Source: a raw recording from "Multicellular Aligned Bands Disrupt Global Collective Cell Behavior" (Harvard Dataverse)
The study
The authors confine primary pig aortic valve interstitial cells to microcontact-printed circular collagen islands on soft (~20 kPa) polyacrylamide gels and study their collective behaviour. The deposit also holds separate time-lapse and calcium-depletion experiments; this island is from neither.

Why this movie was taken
It is one of many untreated islands revisited about daily, so that islands can be compared over culture days 1-4. Medium is DMEM with 10% FBS, reportedly changed every 48 h. Grey is 10x phase contrast; there is no fluorescent marker (a caspase dye was reportedly added before imaging but is not shown). Cell type is inferred from the paper. The island is nominally 400 µm across; scale is about 1 µm per pixel (inferred). The four frames are at 0, 27.4, 50.8 and 80.1 h; time 0 is culture day 1, about 24 h after seeding. Single cells cannot be followed between frames. The island was relocated and cropped each day, so position, focus and contrast vary; black margins lie outside the camera field. Background was evened out. Island 26-1 should be its neighbour in the same camera field, not a separate dish.

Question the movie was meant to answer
How, if at all, do the shape, arrangement and coverage of cells on an untreated island change over days 1-4?

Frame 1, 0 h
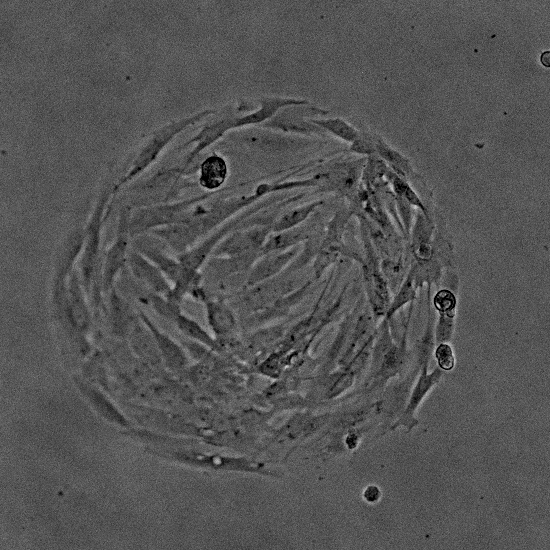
Valvular interstitial cells are the fibroblast-like cells that maintain the aortic valve's matrix. Here a small community of them, presumably pig VICs, grips a printed collagen disc through integrin adhesions. The surrounding gel offers little to hold, so the disc's edge confines them. In such cells, actomyosin pulls on adhesions and neighbours, and on an elastic gel this tension builds up across a connected group. Contact guidance, crowding and tension can all orient cells, while division, death and detachment set their number. Daily visits ask whether an untreated island keeps its shape, order and coverage.

One day after seeding, the cells have already spread and joined into a nearly continuous, round sheet. Long spindle cells curve along much of the rim, as expected where a boundary leaves only the tangential direction free. Interior cells instead lie in oblique, locally parallel bundles that meet at angles, so order is regional rather than island-wide. Coverage is incomplete: a small gap remains between interior cells, and the lower right margin is thin, where one spindle cell ends in a fanned, probably adhesive, protrusion. A few rounded cells sit on the sheet or its edge; they could be dying, unattached or, less likely given their granular texture, dividing.

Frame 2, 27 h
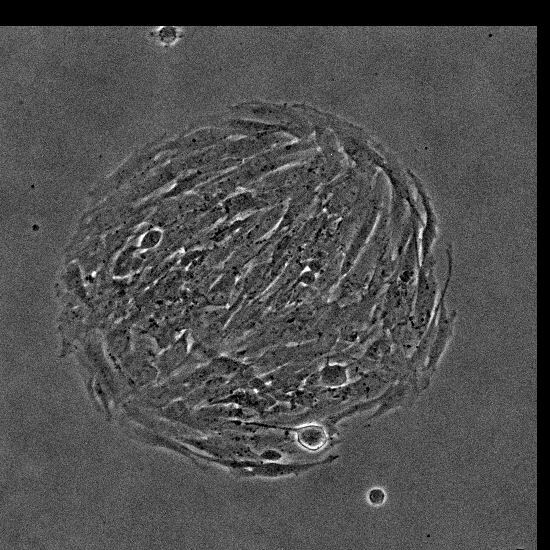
The interior cells have gone from several bundles meeting at angles to one dominant alignment. Most of the central and upper cells now lie along a shared oblique axis, fanning out from the upper right rim, while rim cells still curve along the boundary. Elongated cells pressed side by side tend to align, and shared actomyosin tension could reinforce the axis; daily images cannot separate these causes. The lower left interior held a bundle lying nearly across this axis a day earlier; that bundle has broken up, leaving a mixed region that is now the least ordered part of the sheet.

The community also looks more crowded, with narrower cells, and only small slivers remain near the earlier central gap, which neighbours have probably spread or divided into, though sharper contrast exaggerates the texture. The outline is essentially unchanged, its area within roughly 5% of the day before, so adhesion to the disc is holding against contraction. Spindle cells now line the right margin where rounded cells sat, but the lower right edge is still notched. There, a smooth, bright, rounded cell trails a thin process, as a cell entering division or losing adhesion might.

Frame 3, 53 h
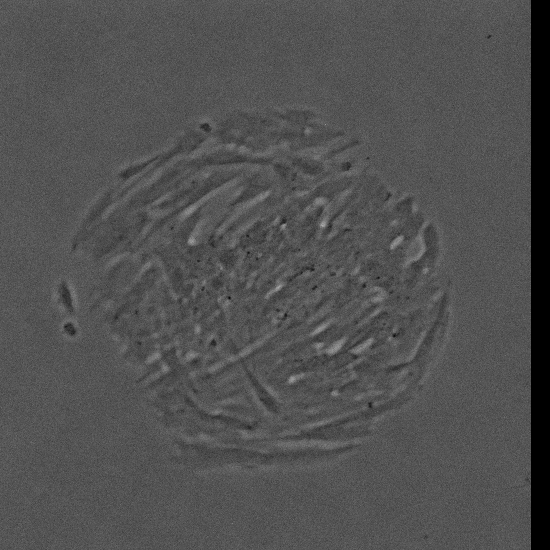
The sheet has probably lost part of its hold at both ends of the cells' shared axis by about 51 h, while keeping most of its coverage. The left and lower left margin now lies inward by roughly 40 µm, a tenth of the island's width, and a lone spindle cell and a small rounded one sit where the rim used to be. At the opposite, upper right margin the edge has flattened inward by perhaps 20 µm. The steep fan and the curved rim cells are gone there, and cells along the axis now meet the edge end-on. Tension along the aligned cells could have overcome adhesion at both places, but local death or detachment would look similar. The softer focus could hide thin cells, but is unlikely to account for the whole lower left recession or for the change in cell direction at the upper right. Adhesion is no longer holding evenly, as it seemed to at 27 h.

Elsewhere the community has repaired its edge: cells now fill the lower right notch, and the bright rounded cell is gone, its fate unknown. The shared axis itself persists. Order is weaker at the lower left, where a few spindle cells lie across the axis.

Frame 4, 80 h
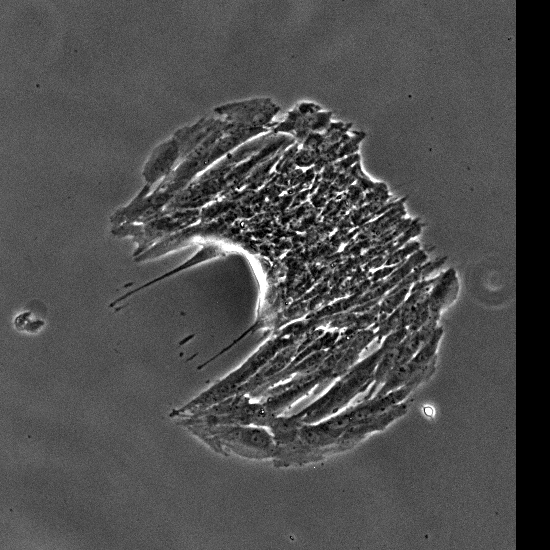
The sheet has failed at its weak lower left margin, most likely by pulling its cells off the disc. An open bay now reaches almost to the island's centre, bordered by a smooth, bright, probably thickened edge. Thin tethers and small remnants trail across the bared area roughly parallel to the cells' shared axis, as retracting cells leave where adhesions hold; cells losing adhesion in other cultures leave such retraction fibres [PMC10165398]. This supports loss of hold over local death alone as the reading of the earlier inward shift, though some cells may also have died.

The upper right margin, at the axis's other end, has drawn in further, to roughly 45 µm inside its 27 h position. It is now serrated by pointed cell ends, with one clear concave arc between two of them. Loss at both ends suggests that tension along the aligned cells outmatched adhesion there, while rim cells along the flanks still hold the outline. Central cells look shorter and compacted, and slits separate neighbours, though sharper focus exaggerates both. About two thirds of the 0 h area remains covered. Daily visits cannot show whether the tear was sudden or gradual, or whether handling helped trigger it.

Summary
Valvular interstitial cells, presumably from pig, grip the collagen disc through integrin adhesions while actomyosin pulls on those adhesions and on neighbouring cells. The sheet probably lasts only where its hold matches that pull. At 0 h (culture day 1) the cells formed a nearly continuous round sheet, with spindle cells curving along much of the rim and interior bundles meeting at angles. By 27 h the central gap had all but closed, and most central and upper cells shared one oblique axis. Crowding, contact guidance and tension could each have contributed. By about 51 h cells had filled the lower right notch, but the left and lower left margin had moved inward by about 40 µm, leaving isolated cells, and the upper right margin, at the axis's other end, had flattened and lost its curved rim cells. At 80 h a bay opened from the lower left almost to the centre, crossed by tethers, and the upper right margin was drawn in further and serrated. Contraction overcoming adhesion explains this best; force was not measured, and death or handling may have contributed.

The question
On this untreated island, shape and coverage did not hold through day 4. The cells were round and nearly complete at 0 h, more crowded and better aligned at 27 h, drawn in at both ends of their axis at about 51 h, and deeply notched at 80 h, after losing about a third of the 0 h area (traced outlines). Covered area was roughly 95% of its 0 h value at 27 h, 85% at 51 h (part of that drop may be soft focus) and 65% at 80 h. Alignment rose mainly between 0 and 27 h (order in the central region about 0.25 to 0.7, where 1 is perfect) and persisted in the remaining sheet. The four frames answer clearly for overall shape and coverage, but only partly for cell arrangement, because focus differs. They cannot give the cause or the moment of tearing. Three other untreated islands viewed for comparison ranged from a small notch to near-complete loss by 80 h, so this outcome is neither unique nor uniform; how common it is needs the full set.

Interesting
1. The main bay and the serrated margin lie near opposite ends of the cells' shared axis, while the flanks hold. Alignment may concentrate tension at those ends. Moderately sure: edge loss in the three comparison islands also lay mainly near the ends of their axes, though these are few islands judged by eye. Fibroblasts confined on soft posts likewise retract and lose area [PMC8478414]. Test: traction force microscopy on many islands, comparing the axis with the tear site, with and without a myosin inhibitor.

2. Both margins that failed at 80 h had already receded by about 51 h, so early recession may predict failure. Low to moderate confidence, given soft focus. Test: hourly imaging with labelled collagen and vinculin, which would also show whether cells release collagen or collagen leaves the gel.

3. The bay has a smooth, concave, bright edge, and the opposite margin has a smaller concave arc between pointed cell ends. Contractile actin along the free edge could shape both. Moderately sure of the shape, less of the cause, since thick edges also brighten in phase contrast. Test: stain F-actin and phosphorylated myosin, then cut the edge by laser and measure recoil.

